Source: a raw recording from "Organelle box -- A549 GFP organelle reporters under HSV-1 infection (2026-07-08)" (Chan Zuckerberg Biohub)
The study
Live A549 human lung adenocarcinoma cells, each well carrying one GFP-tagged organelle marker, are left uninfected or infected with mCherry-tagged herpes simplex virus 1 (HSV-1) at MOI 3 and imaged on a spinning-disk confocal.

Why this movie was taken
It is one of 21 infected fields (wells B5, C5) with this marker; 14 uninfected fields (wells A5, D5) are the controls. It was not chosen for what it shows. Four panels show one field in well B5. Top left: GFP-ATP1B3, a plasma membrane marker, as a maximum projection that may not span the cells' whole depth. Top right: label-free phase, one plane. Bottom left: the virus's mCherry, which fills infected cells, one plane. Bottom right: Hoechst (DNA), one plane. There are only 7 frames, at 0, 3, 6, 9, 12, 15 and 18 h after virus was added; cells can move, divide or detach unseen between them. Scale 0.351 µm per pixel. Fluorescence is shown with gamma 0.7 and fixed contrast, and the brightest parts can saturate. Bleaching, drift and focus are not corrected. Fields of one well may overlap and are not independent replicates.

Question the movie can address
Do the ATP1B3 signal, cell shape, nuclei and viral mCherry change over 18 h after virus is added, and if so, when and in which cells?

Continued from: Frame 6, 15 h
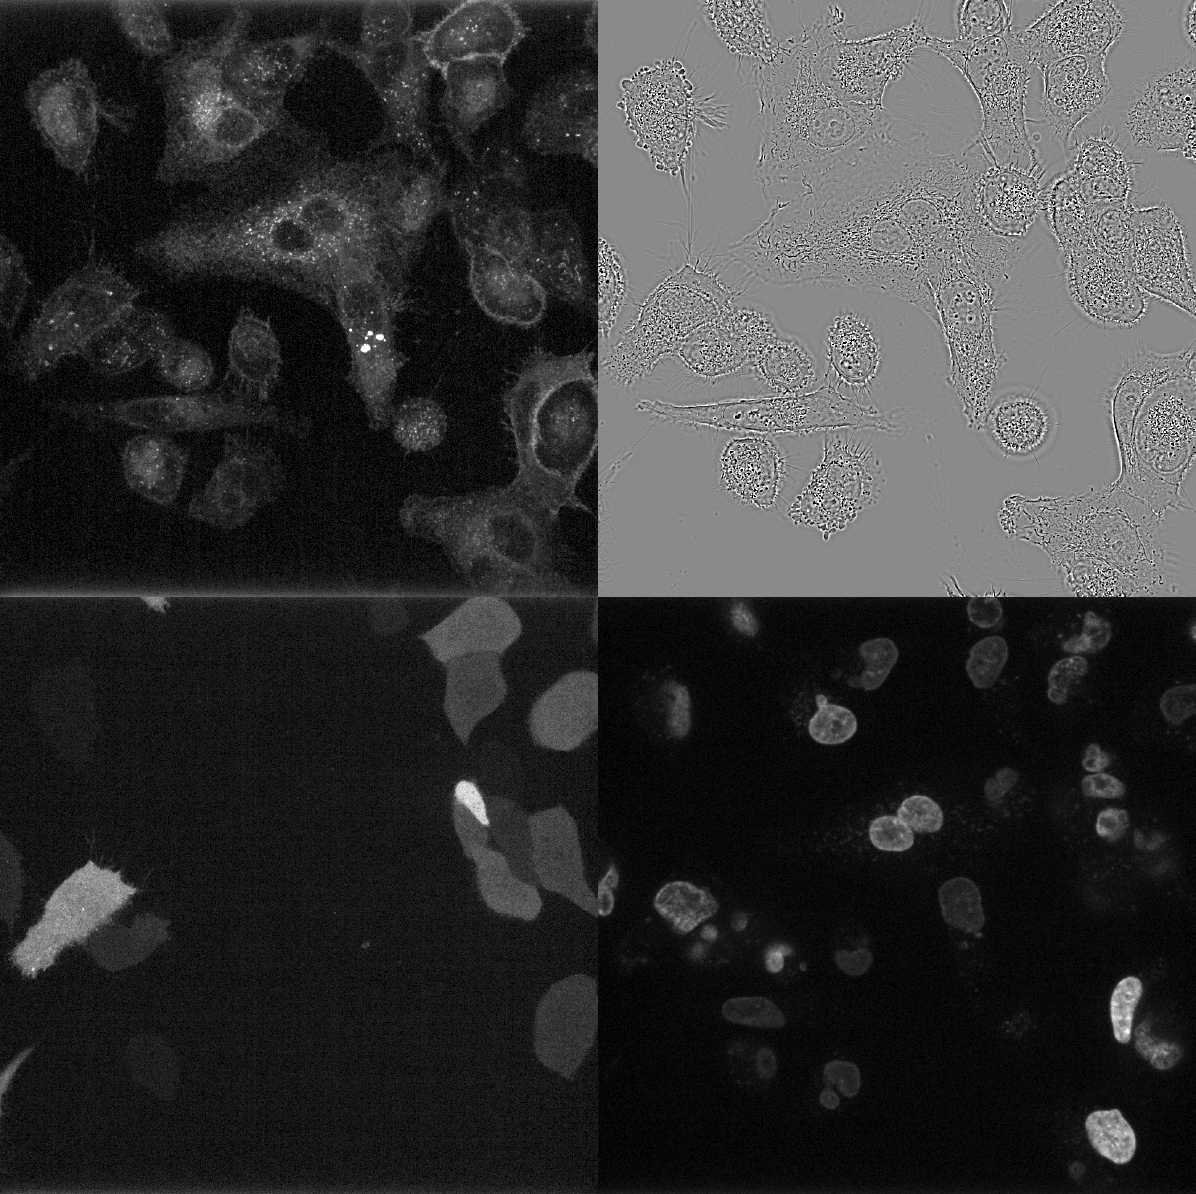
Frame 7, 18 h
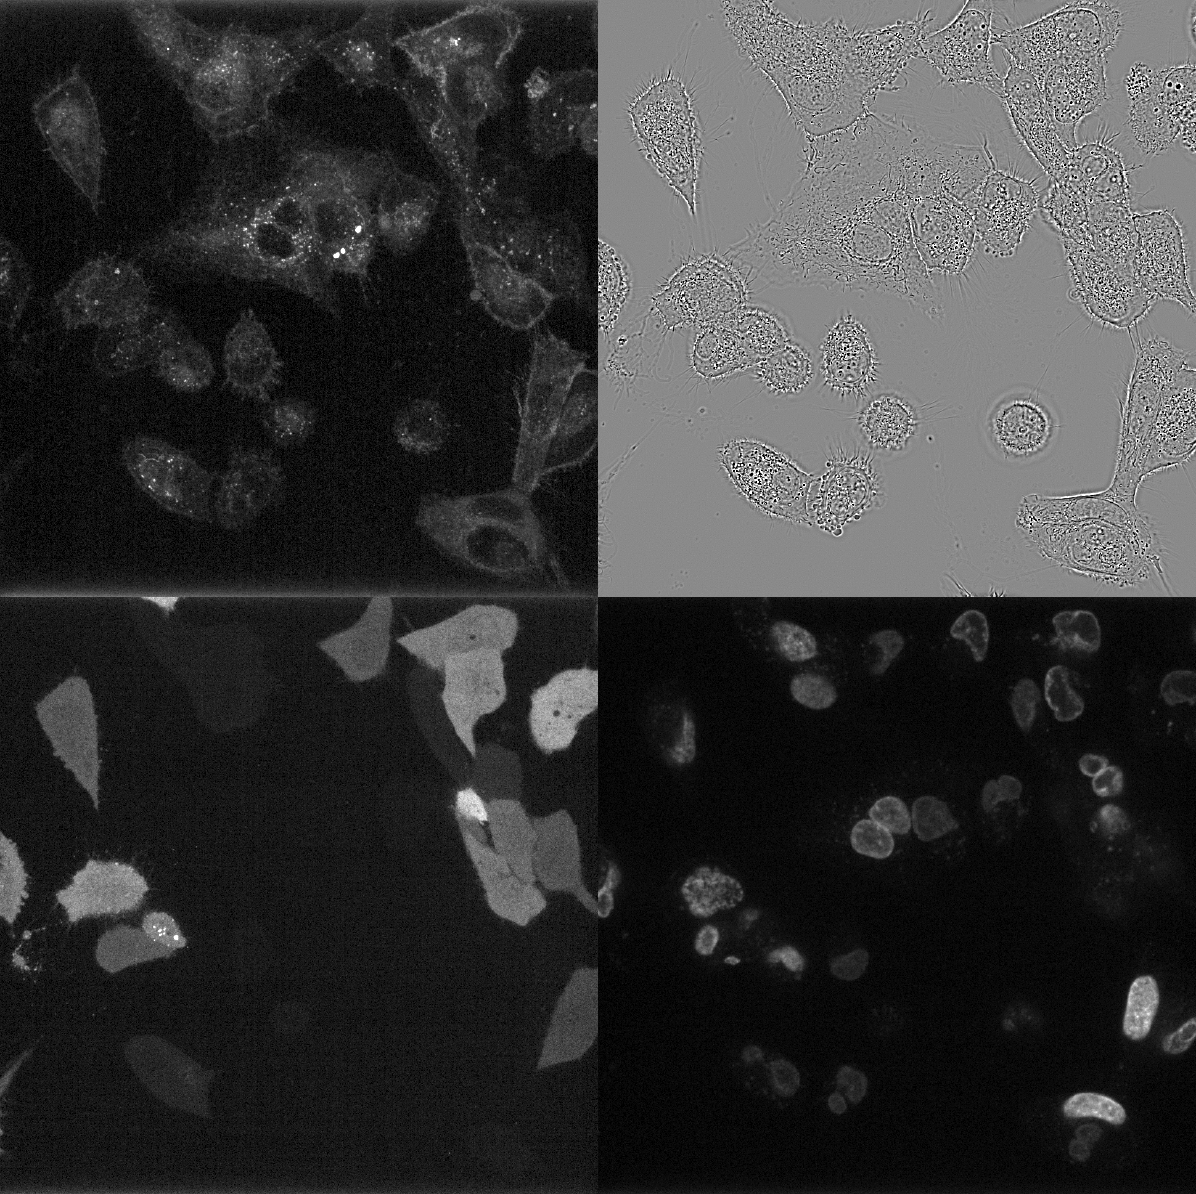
Viral expression is now spread through most of the right-hand group and much of the left, still rising cell by cell. The upper-left cell loses its blebs and lengthens as its mCherry rises, so its earlier contraction was reversible and not a steady step toward death. Several right-hand and upper positive nuclei now show Hoechst rims around pale interiors, supporting chromatin displacement by probable replication compartments.

The first strongly positive cell pulls in and leaves mCherry-bearing remnants at the left margin; its chromatin is coarsely clumped in a smaller nucleus, suggesting late infection or injury. Its small neighbour holds bright mCherry puncta, perhaps in lysosomes or engulfed debris.

ATP1B3 persists at many positive borders, while a lower-left cell, faintly positive at 15 h, brightens and gains internal puncta, suggesting altered trafficking or a focal change. The reporter-dark binucleate cell also gathers perinuclear puncta, and the strongest ATP1B3 cell, still dark, has drawn up against it. The lower-edge spindle is gone; a round, barely positive cell beside its former site is probably the same cell, rounded again.

Mean ATP1B3 across the cells is now about 70% below 0 h and the sheet is open, whereas two uninfected fields lost about 20% and became nearly confluent. The overall retraction and dimming therefore go with the virus-exposed wells, not with imaging alone.

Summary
ATP1B3, the Na⁺/K⁺-ATPase β3 subunit, marks the pump-bearing surface and probably endosomal or Golgi pools. HSV-1 delivers its genome to the nucleus, where viral transcription and replication reorganise host chromatin (known from other work). At 0–3 h, the A549 cells formed a patchy, spread sheet without viral reporter, and one probably completed mitosis. By 6 h, several had contracted and ATP1B3 had begun to dim, still without detectable reporter. By 9 h, mCherry filled two cells, while the strongest ATP1B3 cell had respread. From 12 to 18 h, expression rose cell by cell, reaching about half of the cells with in-focus nuclei at 15 h and two-thirds at 18 h. The first strongly positive cell's chromatin went from patchy at 9 h to a peripheral rim, then mottled, then coarsely clumped; several other positive nuclei showed rims by 18 h. Cells variously rounded, blebbed, respread or stayed attached, and the sheet opened into small groups. ATP1B3 persisted at many positive borders, but its mean signal over the cells fell about 70%, in reporter-dark areas too.

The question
Largely yes, with controls. Viral mCherry is absent as a cell-filling signal through 6 h, present in two cells at 9 h, and widespread but uneven by 15–18 h. Nuclei change in one positive cell from 9–12 h and in several by 18 h, although dim or defocused nuclei limit scoring. Shape changes start by 6 h, before visible mCherry, in both later-positive and persistently dark cells. Two usable uninfected fields (wells A5, D5) did the opposite: they filled their gaps to near confluence and ATP1B3 fell only about 20%, mostly by 6 h. Two other infected fields (B5, C5) lost area and 74–78% of ATP1B3. Retraction and excess dimming thus go with virus exposure, not imaging alone, though few wells were compared. Within this field, positive areas were no dimmer than dark ones, so visible expression does not predict the loss. Internal puncta stand out increasingly in infected fields but not in controls, partly because the diffuse signal fades.

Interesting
1. Retraction and ATP1B3 dimming precede the reporter. Host shutoff is one candidate: incoming vhs protein destroys host mRNA early (PMC7925104), though whether the pump turns over fast enough is unknown. Timing is fairly certain, cause is not. Single-cell contraction can reverse, as in the upper-left cell, but an uninfected cell also blebbed and apparently respread, so that alone is not specific. Test with a vhs-deficient virus, UV-inactivated virus, an immediate-early reporter and surface ATP1B3 staining.

2. Some cells resist or delay expression. The binucleate cell, the strongest ATP1B3 cell and two with intensely stained nuclei show no clear mCherry at 18 h, despite MOI 3. They may have received no virus, or aborted infection after entry, as seen in fibroblasts (PMC6570482). Darkness is fairly certain, mechanism unknown. Test with viral genome FISH, ICP4 staining and DNA-content measurement.

3. Chromatin rearrangement may have stages: rim, mottling, clumping, with the nucleus enlarging until the rim stage, then shrinking. This could track replication-compartment growth, then injury. Confidence is moderate for rims, low for the order, seen in one cell. Test with ICP8 labelling, z-stacks, a death dye and a viral polymerase inhibitor.

